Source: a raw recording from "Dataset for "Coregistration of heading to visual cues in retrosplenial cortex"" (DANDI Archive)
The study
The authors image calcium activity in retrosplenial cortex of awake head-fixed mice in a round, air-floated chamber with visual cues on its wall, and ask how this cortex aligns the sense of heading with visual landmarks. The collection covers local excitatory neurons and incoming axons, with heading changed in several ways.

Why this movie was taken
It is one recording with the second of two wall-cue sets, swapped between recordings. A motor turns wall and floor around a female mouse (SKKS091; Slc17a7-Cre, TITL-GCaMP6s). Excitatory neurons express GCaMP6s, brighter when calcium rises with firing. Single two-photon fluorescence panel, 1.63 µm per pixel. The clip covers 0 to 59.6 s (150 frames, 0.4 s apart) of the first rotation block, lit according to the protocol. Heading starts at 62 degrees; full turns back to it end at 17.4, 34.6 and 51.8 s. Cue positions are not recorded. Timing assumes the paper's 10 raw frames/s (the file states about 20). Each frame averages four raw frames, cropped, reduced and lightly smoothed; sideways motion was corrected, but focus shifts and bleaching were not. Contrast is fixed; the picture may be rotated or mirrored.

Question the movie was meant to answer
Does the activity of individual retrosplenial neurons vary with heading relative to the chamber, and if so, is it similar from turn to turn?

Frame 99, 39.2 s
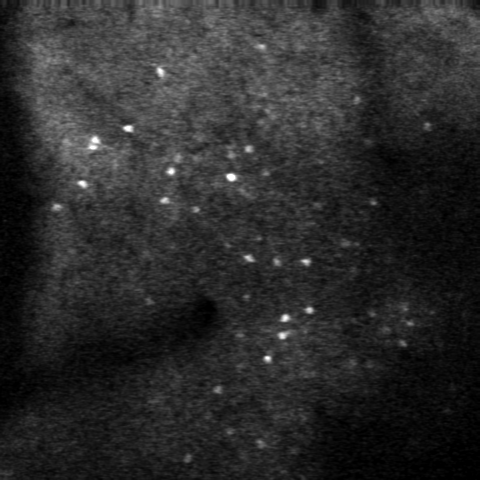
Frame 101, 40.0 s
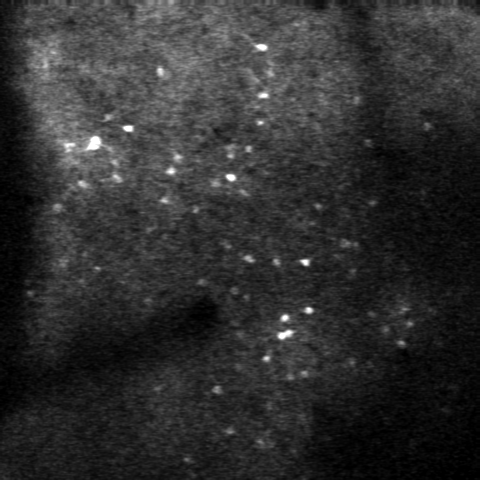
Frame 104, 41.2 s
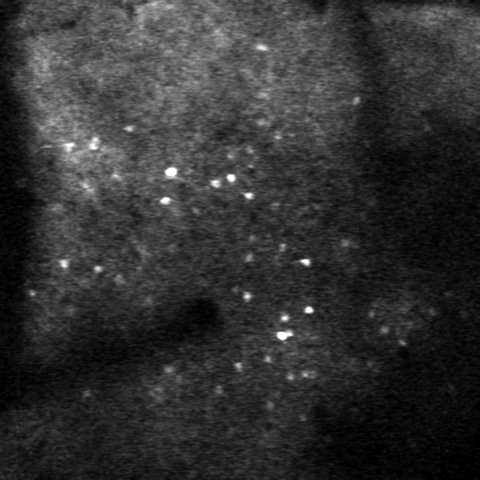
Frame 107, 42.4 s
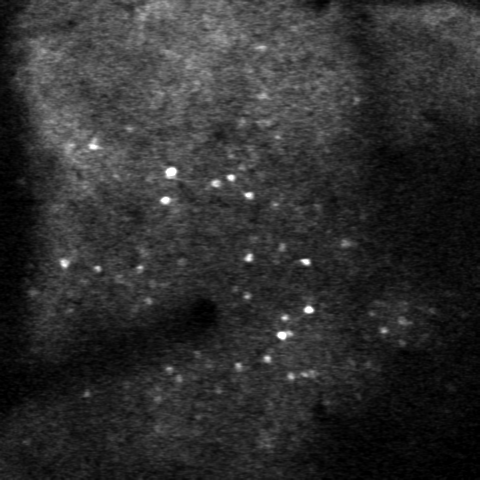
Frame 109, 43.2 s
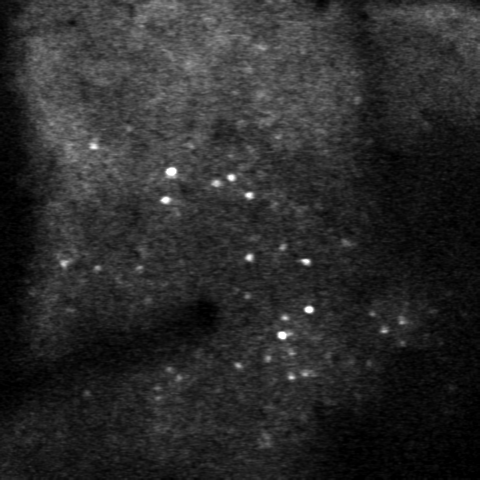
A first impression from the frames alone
Turn three may be imaged in a slightly different plane: usual cells vanish and others appear for about 10-15 s. Seen: the cell farther below the cluster core, present in most frames through 37.2 s, is missing or very faint from 38.8 s until about 56-57.6 s. A cell closer below the core is lost from about 44-45.6 s and returns by 54.4 s. Over the same period a neighbouring cell below the core and three or four small cells well beyond the cluster become clear and then weaken. Notes 14 and 15 treat the focus shift as largely over by 40.4 s because the pair and core recover. Inference: large bright cells could recover while a residual axial offset swaps small ones, so the break in repetition on turn three might be partly optical. A real change of active ensemble remains possible, since cells can fall silent by themselves.

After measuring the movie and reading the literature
Focus slipped briefly; later cell swap looks neural
During the third turn the image slipped, probably in depth, for one to two seconds and mostly recovered within a few seconds, but a small set of cells (10 lost and 9 gained of 273 sites) stayed changed for longer, which fits changing neural activity better than a lasting focus error, although no depth stack exists to prove it.

The test that would settle this, comparison with a depth stack, cannot be run. Texture of tissue without active cells is the substitute, and one part of it came out against my reading: around the cluster and patch it is not fully restored for several seconds.

Seen: 7 of 7 cells named changed, each at its own time. The far cell is low from 38.4 to 56.4 s, the near cell from 45.6 to 52.4 s, and the neighbour is lit from 40.0 to 52.4 s. The far cell was equally low for 2 s on turn two. Across the field, 10 sites are lost and 9 gained of 273 at 44.4-52 s, against at most 5 and 6 in earlier windows. But sites absent only on turn three number 6 of 441, against 5 and 9 for the other turns, and only 3 of 40 turn-three-only sites last over 6 s. Most of the break is a short burst.

Also seen: a slip at 38.8-40.0 s. Cell-free texture falls from about 0.95 to 0.81, is 0.90 at 40-44 s and 0.94 from 52 s. Measured along the slip's own pattern, the whole field is back in its earlier range from 42.4 s. The reader's refutation test asked for 41 s, so it is not met; an optical share up to about 44 s is likely. Changes at 40.4-44 s do resemble the slip (rank correlation 0.34, earlier windows at most 0.21).

Later they do not: at 44.4-52 s the correlation is 0.01, and the near cell, neighbour and two patch cells are bright together at 42.0-42.4 s before the near cell fades. Against this, 6 of 9 gained sites were up and 4 of 10 lost sites down in the slip, cluster-plus-patch texture is 0.87 at 40-48 s, and at the deepest frame the near cell fell as the neighbour rose. I put a mainly neural cause after 44 s at about 0.8.

A second recording of this mouse repeats slip, burst and later turnover (20 lost, 11 gained of 324; correlation 0.02). Two events in one mouse say nothing about other mice, and movement or arousal as a cause is untested.

Averaging four frames could blur the slip, not create changes of 7-18 s; rigid registration cannot correct depth, and a 60 s excerpt may exaggerate turn three. The nearest paper opened, PMC7318612, already describes false signals from axial shifts. In the passages read, the source corrects X-Y motion and is silent on depth. The use of this result is a caution to exclude about 38.8-44 s.

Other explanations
A. Residual depth offset as main cause of the 10-15 s swap: about 0.12 after 44 s. For: incomplete local texture recovery, 6 of 9 gained sites up in the dip. Against: tests 1-3 above and onsets spread over seconds. Likely contributor at 38.8-44 s. An offset in the opposite direction or a local tilt is not excluded. B. Sideways motion: unlikely; residual rigid shifts at most 0.4 px; distortion within frames during the dip untested. C. Bleaching: unlikely; cells return, and the source states under 1% per minute. D. Fixed heading tuning alone: does not predict a change at headings already passed twice; slow gain on tuning could. E. A movement or arousal event that both shifts the brain and recruits cells: plausible, untested; no behaviour trace here. F. Processing: saturation makes core and pair recovery weak evidence (core cell saturated in 148 of 150 frames, swap cells 0-8). Averaging four raw frames blurs a fast jolt and could mix planes within 0.4 s, but not make a change of 7-18 s. Rigid registration cannot remove depth shifts. The 60 s excerpt could make ordinary slow variation look special to turn three.

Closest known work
PMC7318612 (passages opened) is nearest: axial shifts of several microns in awake mice give false intensity changes; it notes that somata about 10 µm wide change relatively little. Same: depth slip in head-fixed mouse imaging. Differs: synapses in V1, with a reference volume. PMC7438634 (passages opened): locomotion modulates single retrosplenial neurons more than V1; no depth slip or turn-by-turn swap in the passages read. PMC10082791 (source, passages opened): heading tuning and trial reliability, not the slip. PMC9518861 (abstract only): motion artefacts are hard to tell from neural signals without a second channel. PMC10932540 and PMC5557927 (abstracts only): retrosplenial heading and sparse ensembles. Left as new: only this instance, in two recordings of one mouse.

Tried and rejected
A 'strict' mask gave texture of 0.87-0.88 at 44-52 s, like a second slow drift; its difference map showed variable cells left unmasked. Remasking gave 0.92-0.935, and the projection was repeated with that mask. Projection units are normalised by noise-free size; the dip frames themselves read 3-5 because they include their own noise, so only other frames are interpretable. Depth of dark unlabelled spots did not work as a depth gauge: only 0.86 at the dip and up to 1.29 in the burst. First alignment of 16005678 was at the edge of its search range and wrong; redone at 11 degrees, correlation 0.68. There the near, far and most appearing sites are detectable within 1-4 px, but far cell and neighbour were not bright together (far cell mean 7 when the neighbour was bright), (402,322) was weak and displaced, and depth is unknown: weak support at most. The turn-exclusive counts have no shuffle test.

